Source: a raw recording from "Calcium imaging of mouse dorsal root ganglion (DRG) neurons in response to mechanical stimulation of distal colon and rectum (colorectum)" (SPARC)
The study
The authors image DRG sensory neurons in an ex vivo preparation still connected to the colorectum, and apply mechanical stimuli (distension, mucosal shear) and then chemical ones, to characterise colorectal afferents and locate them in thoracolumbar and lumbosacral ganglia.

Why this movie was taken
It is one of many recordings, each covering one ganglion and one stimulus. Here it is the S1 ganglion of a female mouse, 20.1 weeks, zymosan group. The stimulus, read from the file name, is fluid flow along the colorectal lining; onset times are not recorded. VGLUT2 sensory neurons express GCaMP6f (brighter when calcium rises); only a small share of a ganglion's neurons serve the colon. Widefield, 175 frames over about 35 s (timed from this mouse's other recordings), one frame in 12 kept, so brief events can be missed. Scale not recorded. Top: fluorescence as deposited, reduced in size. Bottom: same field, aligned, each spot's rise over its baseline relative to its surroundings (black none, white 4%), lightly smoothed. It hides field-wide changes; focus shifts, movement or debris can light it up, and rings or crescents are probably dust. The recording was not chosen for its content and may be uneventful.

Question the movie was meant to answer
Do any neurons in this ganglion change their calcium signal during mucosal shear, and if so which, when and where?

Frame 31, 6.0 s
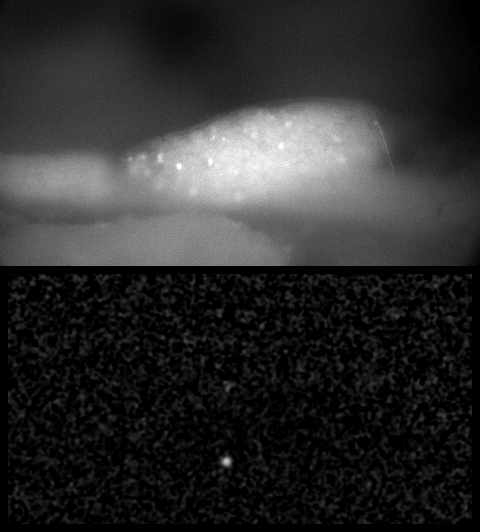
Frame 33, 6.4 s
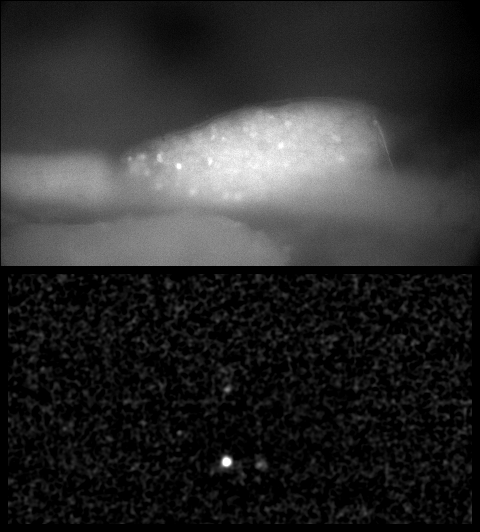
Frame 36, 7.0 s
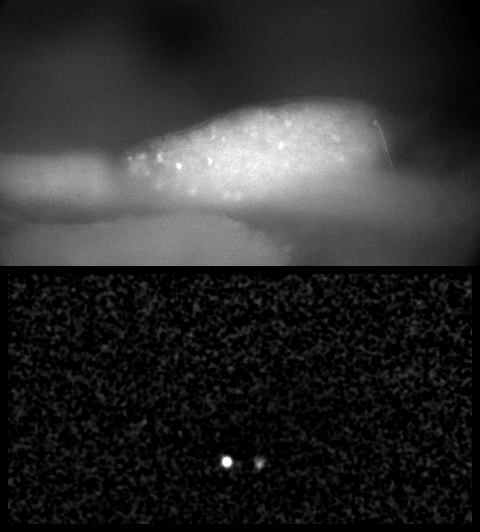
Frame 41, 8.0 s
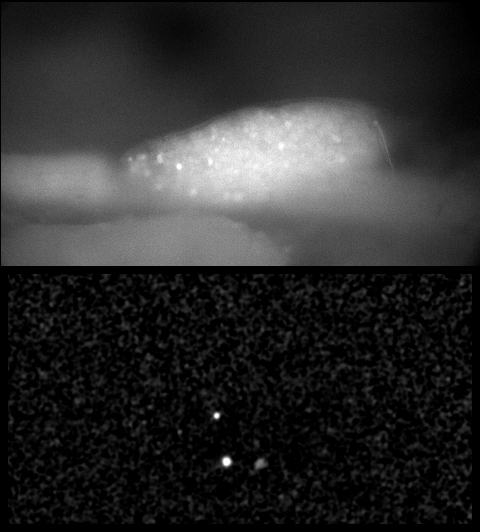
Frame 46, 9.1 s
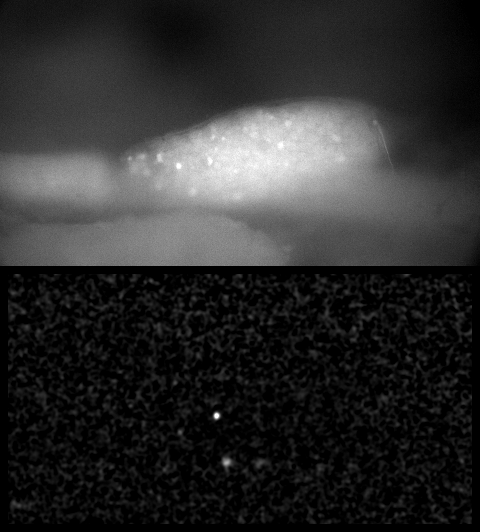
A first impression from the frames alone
A possible fifth responder: the brightest resting soma rises weakly from about 6.4 to 9.1 s, then falls silent while jolting continues. A small compact point appears in the relative-change view at 6.4 s and is in the same place at 6.8, 7.0, 7.8, 8.0, 8.9 and 9.1 s. It looks clearest near 8.9 to 9.1 s, while the first neuron is already falling. It is not evident at 9.9 s or later in the close-ups. The notes put it down to slight misalignment. The ganglion is jolted until about 28 s, so misalignment on a bright cell should recur through that whole span. One transient lasting about three seconds, in step with the first wave of responders, better fits a calcium rise in a cell whose high resting signal makes the fractional change small. This would mean that bright resting cells are under-counted by a fractional measure. The signal is barely above the flicker, so misalignment remains possible.

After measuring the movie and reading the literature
A faint glow probably caused by focus shift
One bright nerve cell does brighten faintly when flow starts, but several cells at the same end of the ganglion brighten with it and it does nothing in a second flow recording, so a small focus shift is more likely than a response to flow, though depth was never recorded.

Is the brightest resting neuron near the tapered end of this S1 ganglion a fifth cell responding weakly to flow? Probably not, but the cause is inferred: depth was not recorded, no calcium-independent channel exists, and one focus test failed.

The spot is real. The soma rises from 12 to 51 panel units (about 0.2% to 0.8%) in frames 33-46, against a background maximum of 28.9, the largest change of 94 non-responder blobs. It is filled, not a crescent. But it fades gradually after 9.1 s and reaches zero only once the jolts end.

It is also not alone. Six of six other chosen left-end somata rise with it, correlation 0.75, which is the first reader's own refutation criterion. The strict count is smaller: 3 of 21 left-end blobs exceed z 3 in the unclipped fluorescence. Displacement alone leaves +16 units in the target; adding the other left somata leaves +4.3, with SD 4.1 elsewhere. So neither sideways misalignment nor a private response is needed, although this regression could hide a response that coincides with the shared signal.

A focus change is the best account, about 70%. The seven of 90 unclipped blobs that clearly gain contrast in a distension recording all rise here, and 13 of 18 that lose it fall (r 0.60; at most 0.31 in ten other windows). That recording shows movement crescents. In the second shear movie the target is flat while three clear responders respond.

Measurements against me: left texture and pial edge do not sharpen; the r drops to 0.24-0.38 without its most influential blobs; the other distension movie agrees weakly, and not at the left end alone; two somata that rise here fall in distension; the target leads here but not there; and (143,156) and (130,158) keep +6.9 and +6.2 after the shared signal is removed, about 2.7 and 1.8 SD. A weak shared calcium rise therefore keeps about 12%, a private response 8%.

The panel's subtraction of surroundings turns sharpening into apparent brightening, and one frame in 12 hides movement within a jolt. The target's core is clipped, so its raw fluorescence cannot settle this; the flank shows no rise, a weak test.

The nearest paper opened, PMC7991386, reports movement above 30 micrometres during these stimuli and warns of false soma signals. PMC6513768 scores 3% rises within 200 ms, which this is not. What remains as new is one more example: compare a faint responder with its bright neighbours before counting it.

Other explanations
1. Weak shared calcium rise, or calcium-linked scattered light, in several left-end somata at flow onset: about 12%. For: change is seen on somata and not in texture; timing matches R1 and R2 (r 0.73 with R1). Against: target absent in the second shear movie; resemblance to the distension pattern.
2. A private calcium response of the target (fifth responder) on top of a shared change: about 8%. For: largest change of 94 blobs, slower decay. Against: residual +4.3 in the window with SD 4.1 elsewhere, after the six-plus-one other left somata and displacement are regressed out (this regression could also remove part of a true response that coincides with the shared signal); no response in the second shear movie.
3. Sideways misalignment alone: about 8%. For: displacement terms explain 56% of the target's variance. Against: leaves +16.2 in the window (SD 4.6); filled spot; jolts of similar in-plane size continue to about frame 140 while the spot fades.
4. Noise or display: about 2%. 51 against a background max of 28.9.
Detection control: a simulated +0.8% bump on 4 of 4 aligned unclipped somata was recovered as +0.57 to +0.61%. It was not run on the target, which is clipped.

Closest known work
Nearest: PMC7991386 (opened, passages). Same: preparation, stimuli, and the warning that movement gives false soma signals. Differs: in-plane correction; this recording not discussed in the passages read. Left as new: only one more example of a known artefact.
PMC6513768 (opened, passages). Same group, distension and shear in L5-S1 ganglia; counts a transient when signal rises 3% within 200 ms, so a slow 0.8% rise would not be scored. Differs: no such artefact treated in passages read.
PMC7318612 (opened, abstract passages). Axial shifts cause intensity fluctuations and alter apparent correlation of activity with running. Differs: two-photon imaging of cortical synapses.
PMC9518861 (opened, abstract passages). Movement artefacts are hard to tell from neural signals; a second channel helps. Differs: a two-channel method, no ganglion.

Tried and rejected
Absolute trace of the target core: clipped at 8 bits. Sideways misalignment alone: insufficient. Crescent test: spot is filled, so that criterion does not refute the first reader. Focus test on soma-free texture: came out against my reading. Leverage and other-window tests of the distension comparison, added on review: it weakens but stays positive, and is strongest in this window. Under-counting of bright cells by a fractional measure: untested. Searches returned no report of this case.
Could processing make it? Yes in part. The panel subtracts surroundings and clips falls at zero, so a sharper soma looks like a rise, and smoothing in time merges jolts. One frame in 12 was kept, so movement within a jolt is unseen. The rise of neighbours such as (143,156) and (193,191) is also found in the top panel, so it is not created by the panel alone; for the clipped target this cannot be checked.

